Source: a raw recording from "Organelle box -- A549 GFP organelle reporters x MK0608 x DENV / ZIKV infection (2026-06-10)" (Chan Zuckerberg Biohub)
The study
Live A549 human lung adenocarcinoma cells carrying a GFP organelle marker and an mCherry virus reporter are filmed with or without dengue or Zika virus, and with the viral replication inhibitor MK-0608 or its solvent DMSO.

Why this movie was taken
It is one of 16 fields of the Zika virus plus DMSO (vehicle) condition with this marker; comparison conditions are Zika plus 30 µM MK-0608 and uninfected cells with either treatment. It was not chosen for what it shows. Top left: GFP-TOMM20 (mitochondrial outer membrane), maximum projection that may not span the cells' whole depth. Top right: label-free phase, one plane. Bottom left: mCherry pAL17, a ZIKV translocation sensor; from general knowledge, not the record, such sensors are anchored in the endoplasmic reticulum and move into the nucleus if cut by the viral protease. Bottom right: merge, GFP green, mCherry magenta. Spinning disk, 0.352 µm per pixel. Four frames, at 0, 6, 12 and 18 h after the first; filming began a few hours after virus was added, dose not given. Cells can move, divide or detach unseen between frames. Fixed contrast, gamma 0.7; brightest parts can saturate. No bleaching, drift or focus correction.

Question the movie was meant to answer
Over 18 h in a Zika-exposed, vehicle-treated well, do the sensor's distribution, the mitochondria or the cells' appearance change, and if so when and in which cells?

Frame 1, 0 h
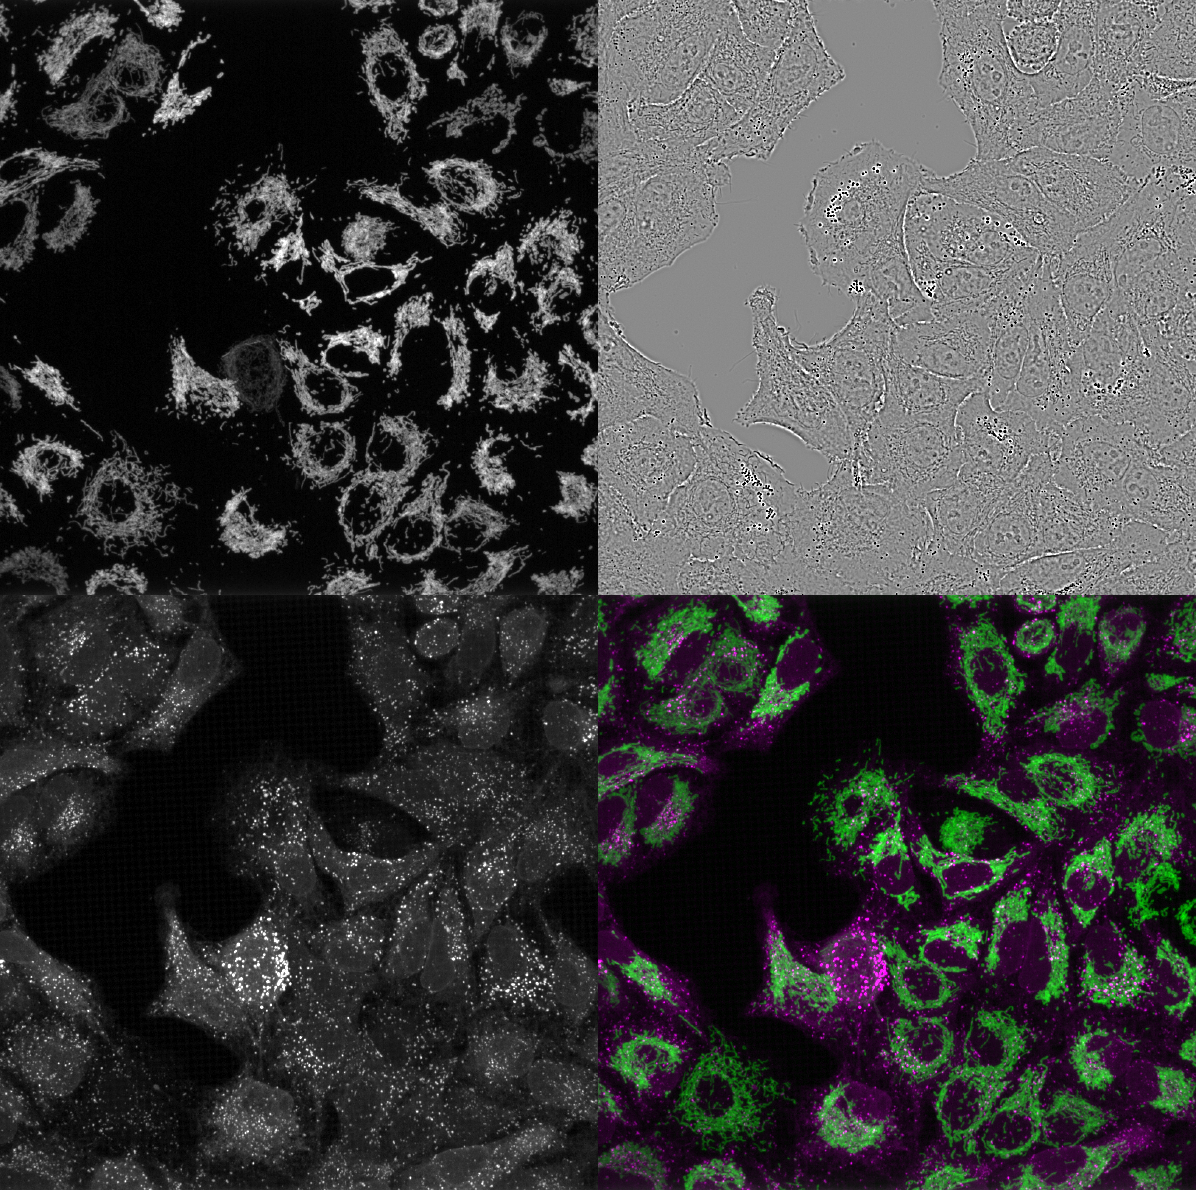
These A549 lung epithelial cells form a spread, partly confluent sheet with an open gap, and most look healthy: they lie flat, with lamellar edges, and nuclei and nucleoli are visible in phase. GFP-TOMM20 marks the mitochondrial outer membrane, where TOMM20 helps receive imported proteins. Mitochondria form dense tubular networks that ring the nucleus or sit to one side of it, with shorter pieces toward the periphery. Expression varies, and one cell beside the gap has a faint but still filamentous network.

Zika virus enters by endocytosis, translates its RNA genome into one polyprotein at the ER and replicates in remodelled ER membranes. Its NS2B-NS3 protease cuts that polyprotein and, if the sensor works as usual, would also release mCherry to enter the nucleus. DMSO should leave replication unblocked.

At this first time point the sensor gives a low cell-wide signal with many puncta, possibly mCherry collected in lysosomes, since mCherry withstands acid. Several nuclei already look modestly brighter than their surroundings, but none stands out strongly, so this is the baseline for judging later translocation. The faint-TOMM20 cell has the brightest puncta, which more likely reflects reporter expression than infection. Clustered refractile granules in some cells may be lipid droplets or vacuoles.

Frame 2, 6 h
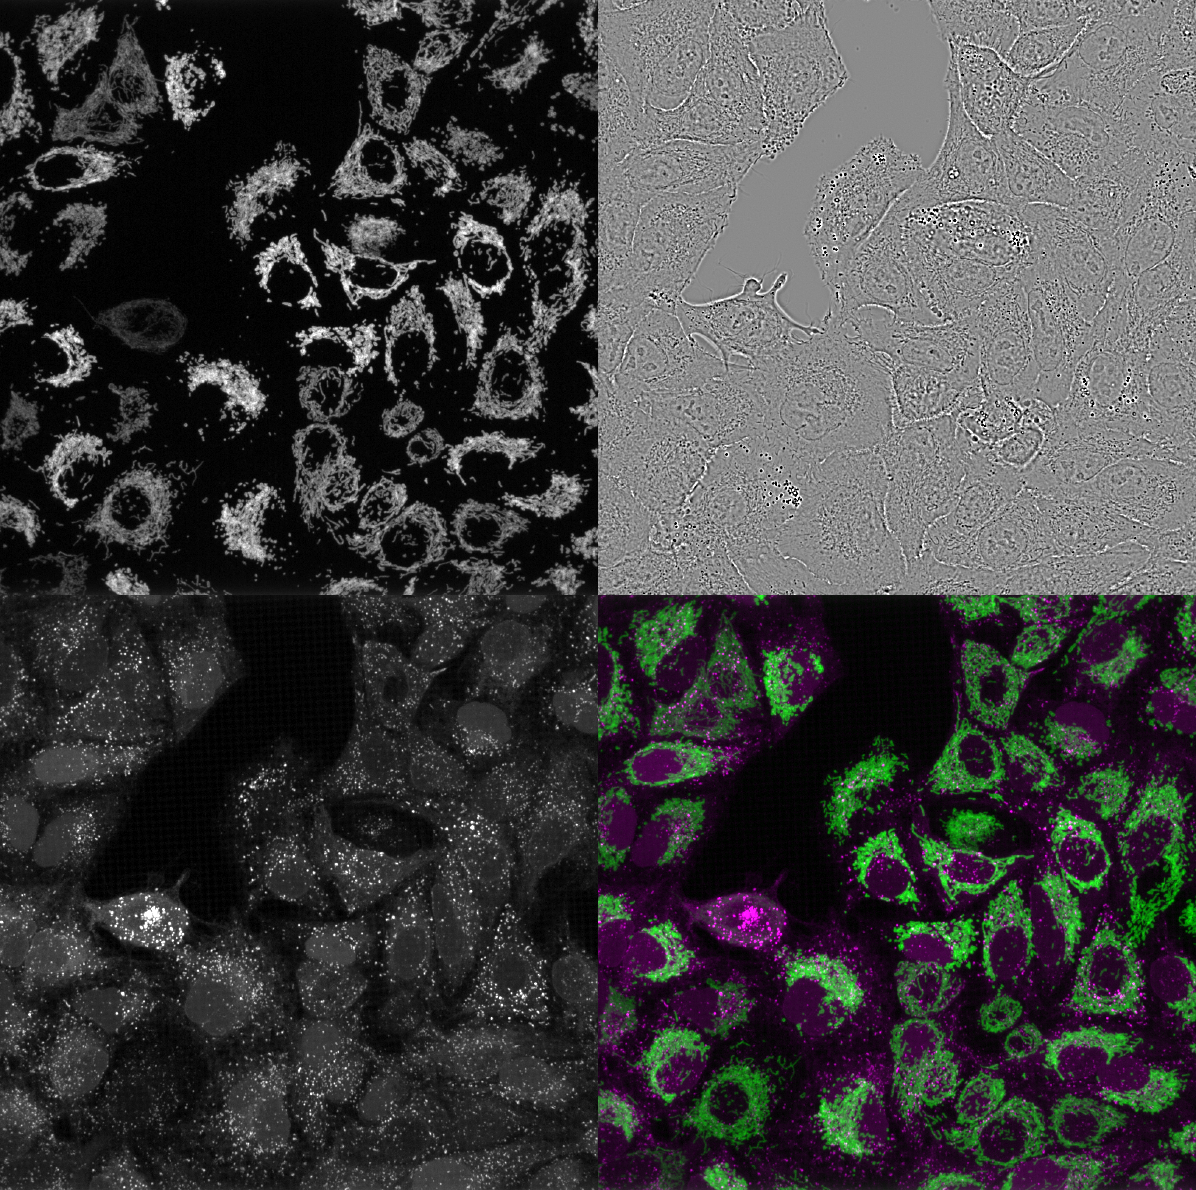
Some cells may be starting to accumulate mCherry in the nucleus, the pattern expected if Zika NS2B-NS3 is now being made and is cutting the sensor. Smooth, oval nuclei stand a little further above the cytoplasm in cells on both sides of the gap, but the change is small, from about 1.4 to 1.6 times the surrounding signal. Some uninfected nuclei look this bright, so no single cell can be called infected yet. Others show little contrast, which could reflect infection timing or reporter level. Puncta persist, and uninfected cells have them too, so they are probably a separate mCherry pool.

Mitochondria change little across the sheet. A few cells carry shorter rods and granules, but many keep long tubules, and the crescents beside the nucleus were already present at 0 h and are common in uninfected cells. Zika fragments mitochondria in retinal epithelial cells (PMC7381349), but such a response is not yet clear here.

The faint-TOMM20, strongly mCherry-positive cell has apparently migrated to the gap edge, where its puncta have clustered and its margin is thick and curled. The sheet has spread to narrow the gap from about 5,000 to 2,800 µm², and two small adjacent cells with compact mitochondrial rings may be recent daughters. No widespread death is visible.

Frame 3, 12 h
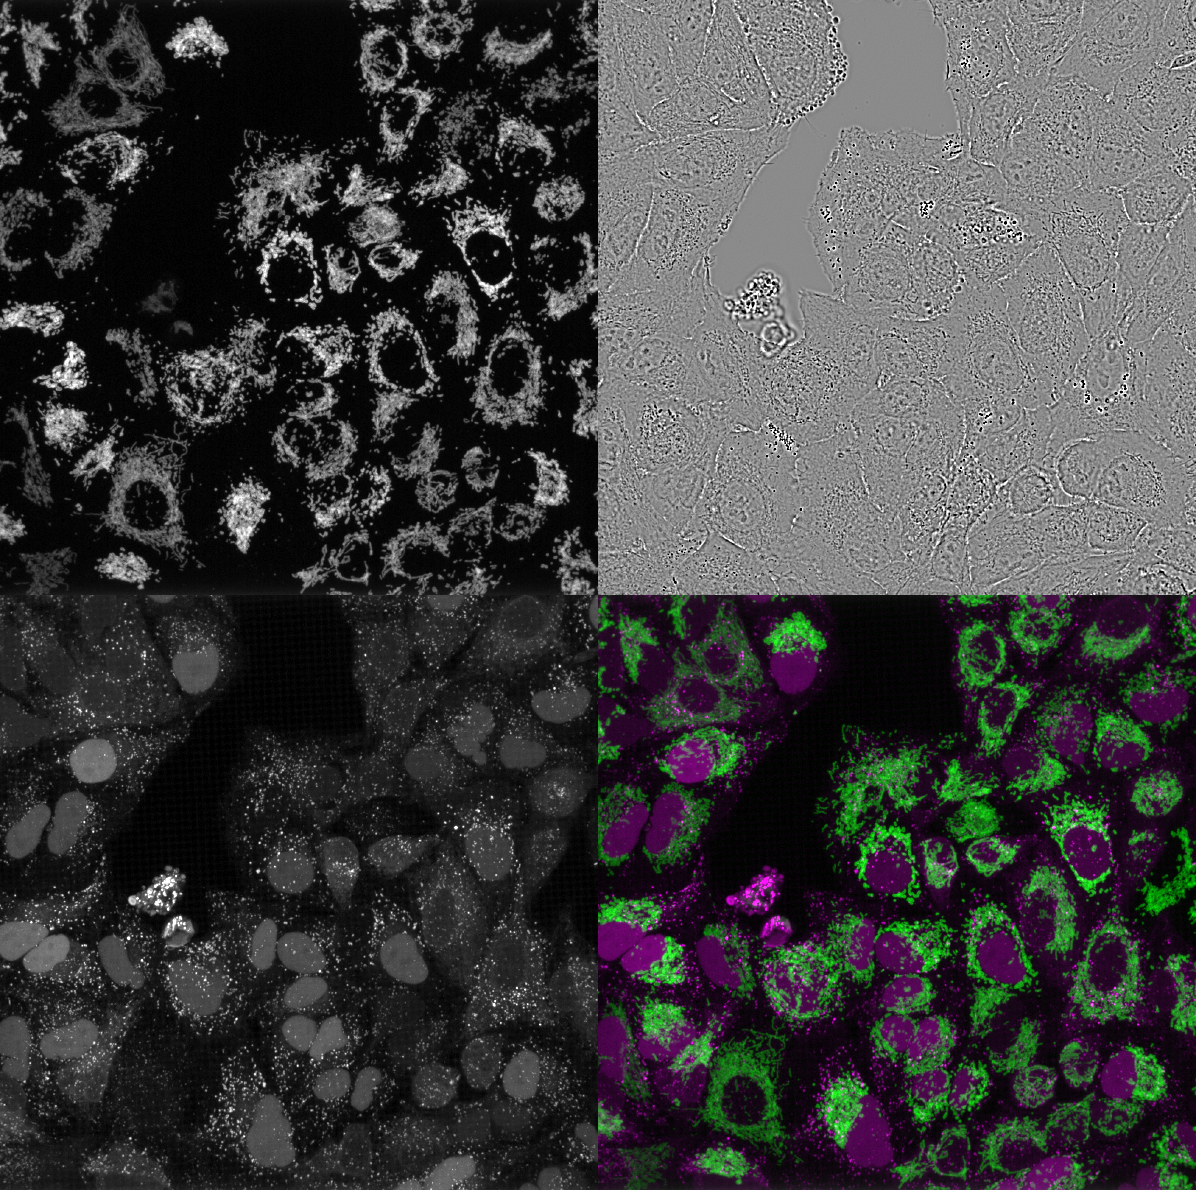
The sensor response has spread to much of the sheet. Smooth nuclei now stand well above dimmer surrounding cytoplasm in cells on both sides of the gap, at about 3.5 times the surrounding signal in clear responders, a large step up from 6 h. This fits Zika protease cutting more sensor as viral protein accumulates, with freed mCherry leaving the cytoplasm and collecting in nuclei. Uninfected and MK-0608-treated fields filmed in parallel show no such widespread change by this time, which supports a link to viral replication. Puncta persist in many responding cells, supporting a separate pool.

Mitochondria in several cells with bright nuclei are now short rods and granules, while a large cell with a dark nucleus keeps long tubules. That hints at a link to infection, but this cell also has little sensor signal, so it may be infected without reporting it.

The faint-TOMM20 cell at the gap edge has apparently died, leaving two refractile, mCherry-rich bodies that resemble apoptotic remnants. Its curled margin at 6 h was probably early distress; the cause is unclear. A responder at the upper gap edge is still spread, but its mitochondria have gathered into a granular cap and round granules or blebs now line its free margin, where only one corner had them at 6 h; this may be early stress. Most neighbouring cells remain flat and attached, and paired small cells suggest division continues.

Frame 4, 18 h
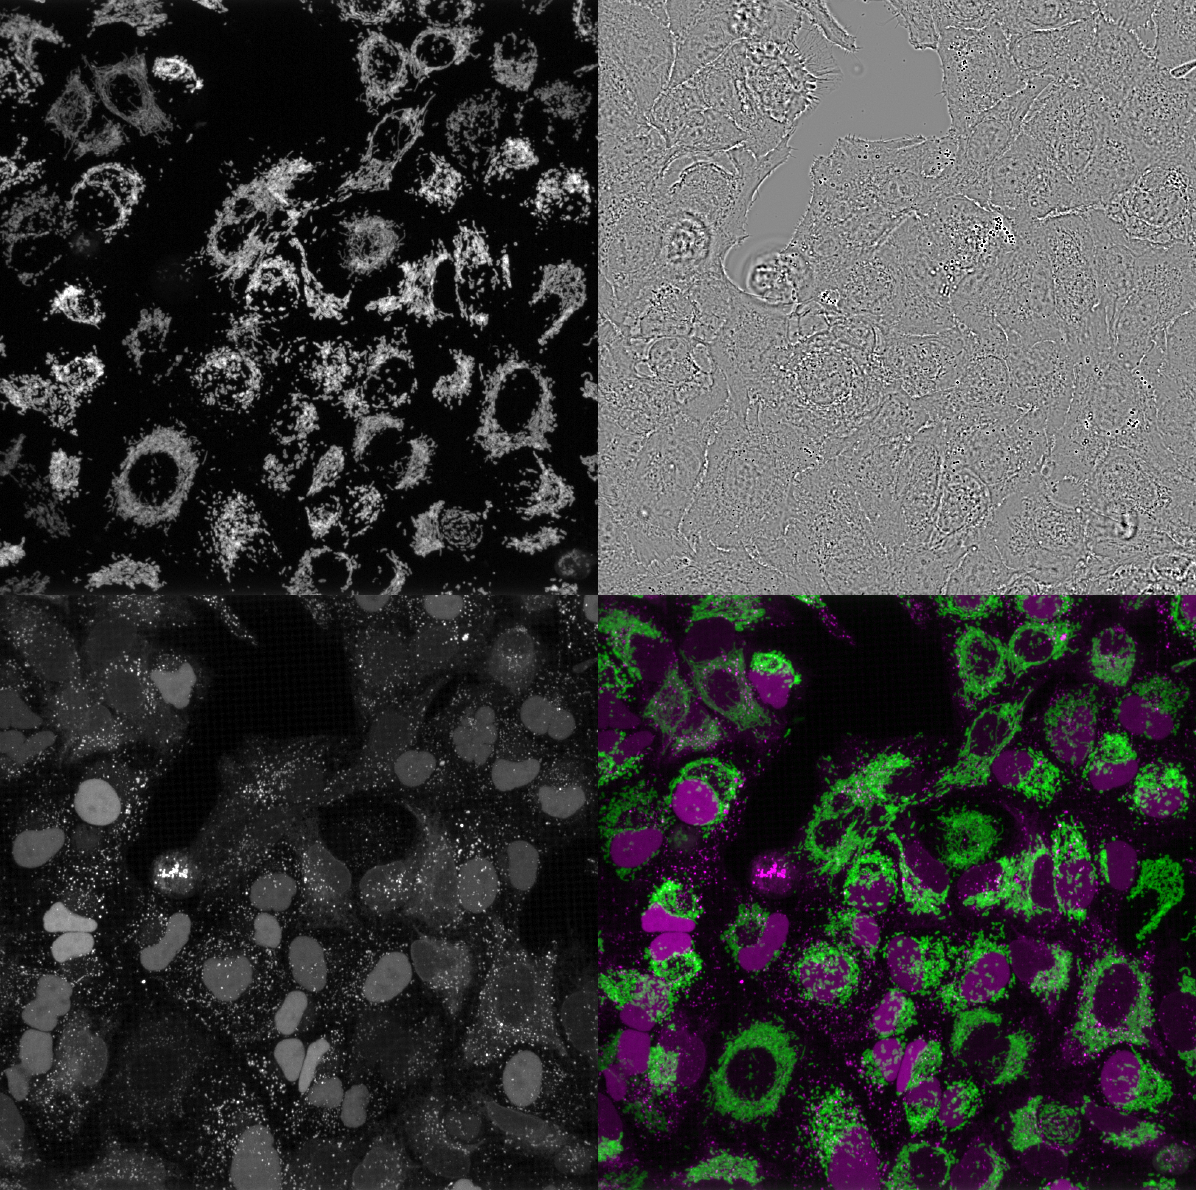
The sensor response deepens in cells that already show it, while few new cells join. Smooth mCherry-rich nuclei are about as common as at 12 h, but clear responders have climbed from about 3.5 to 5.4 times the surrounding signal as nuclei brighten and cytoplasm dims. Cleaved mCherry is therefore probably still accumulating; recruitment, rather than the reaction, has stalled, perhaps because the remaining cells are uninfected, resistant or late.

Mitochondria in many responding cells are short rods and granules, and the pieces are shorter on average around bright nuclei than dark ones. The large dark-nucleus cell still has a dense network, now drawn into a compact ring, and another low-sensor cell keeps fine tubules. The share of short mitochondria has risen since 0 h here but barely in uninfected fields imaged the same way, which strengthens the link to infection over light stress, though the difference is modest.

Several bright nuclei are notched or bean-shaped, a few of them already so at 12 h, some beside clustered mitochondria. Zika replication vesicles can gather on one side of the nucleus in A549 cells (PMC13288479) and might indent it; that is a guess here, since uninfected cells also include lobed nuclei. The responder at the upper gap edge whose margin was granular at 12 h has pulled in, leaving retraction fibres and a small, dense mitochondrial cluster, probably cytopathic stress. The earlier dead cell's mCherry probably persists in a rounded remnant almost without TOMM20; a second rounded body with little of either reporter lies over the sheet nearby, its origin unclear. Most of the sheet remains attached and the gap keeps closing.

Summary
Zika virus makes its proteins as one polyprotein in the ER, where its NS2B-NS3 protease cuts them apart. If the sensor works as usual, the same protease frees mCherry to enter the nucleus, as a similar ER-anchored reporter does during dengue infection (PMC9640912). At 0 h the A549 cells were flat and mostly healthy, with tubular GFP-TOMM20 networks, sensor puncta and only weak nuclear signal. By 6 h nuclear signal had risen only slightly and mitochondria had changed little. By 12 h the nuclear response was strong and spread through much of the sheet, fitting accumulating viral protease. One cell at the gap edge, with very bright sensor puncta and faint TOMM20, had apparently died. By 18 h about as many nuclei were bright, but they stood further above a dimmer cytoplasm; responding cells often had fragmented mitochondria, and one responder, its margin already granular at 12 h, had retracted. Most cells stayed attached and the gap narrowed from about 5,000 to 1,400 µm², so the sheet survived well after the sensor responded.

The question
Largely answered for the sensor. Nuclear signal in clear responders goes from about 1.4 times the surroundings at 0 h and 1.6 at 6 h, which is barely above baseline, to 3.5 at 12 h and 5.4 at 18 h. The main onset is between 6 and 12 h; after that few cells join, but responders keep brightening. It appears on both sides of the gap, but not in every cell. A second Zika plus DMSO field behaves alike, two uninfected fields show no such change, and two MK-0608 fields show bright nuclei mainly at 18 h and in a minority of cells. The response thus needs virus and is delayed by blocking replication. Mitochondria shorten mainly from 12 h, most clearly in bright-nucleus cells, and the share of short pieces barely rises in the uninfected fields; perinuclear clustering alone is not informative, since uninfected cells show it. Cell appearance changes less: one apparent death by 12 h and one retracting responder at 18 h. Six-hour gaps hide exact onset and make cell identities uncertain, and the few fields compared, one well per condition, are not independent replicates.

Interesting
1. Some cells carry sensor signal yet keep dark nuclei at 18 h, including a large cell within the sheet and the faint-TOMM20 cells beside the retracting responder; their mitochondria remain largely networked. They may be uninfected, late or restricting the virus. The pattern is fairly clear, the cause unknown. Staining for NS3 or double-stranded RNA and interferon-response genes would separate these.

2. Some bright nuclei are notched or flattened by 12 to 18 h, often with mitochondria massed to one side. Replication vesicles, which gather on one side of the nucleus in Zika-infected A549 cells (PMC13288479), may press on them, but crowding or recent division could also do this, and uninfected cells include lobed nuclei. Confidence is low. Imaging ER, NS3 and lamin in 3D, with and without MK-0608, would test it.

3. The cell with the brightest puncta died while most responders survived. Reporter overload is possible, but in an uninfected field cells with similarly bright puncta are present in every frame, so bright puncta alone need not kill. Early viral killing remains possible too; one cell supports neither strongly. Comparing death against initial mCherry level across uninfected and Zika wells, with a caspase dye, would help.

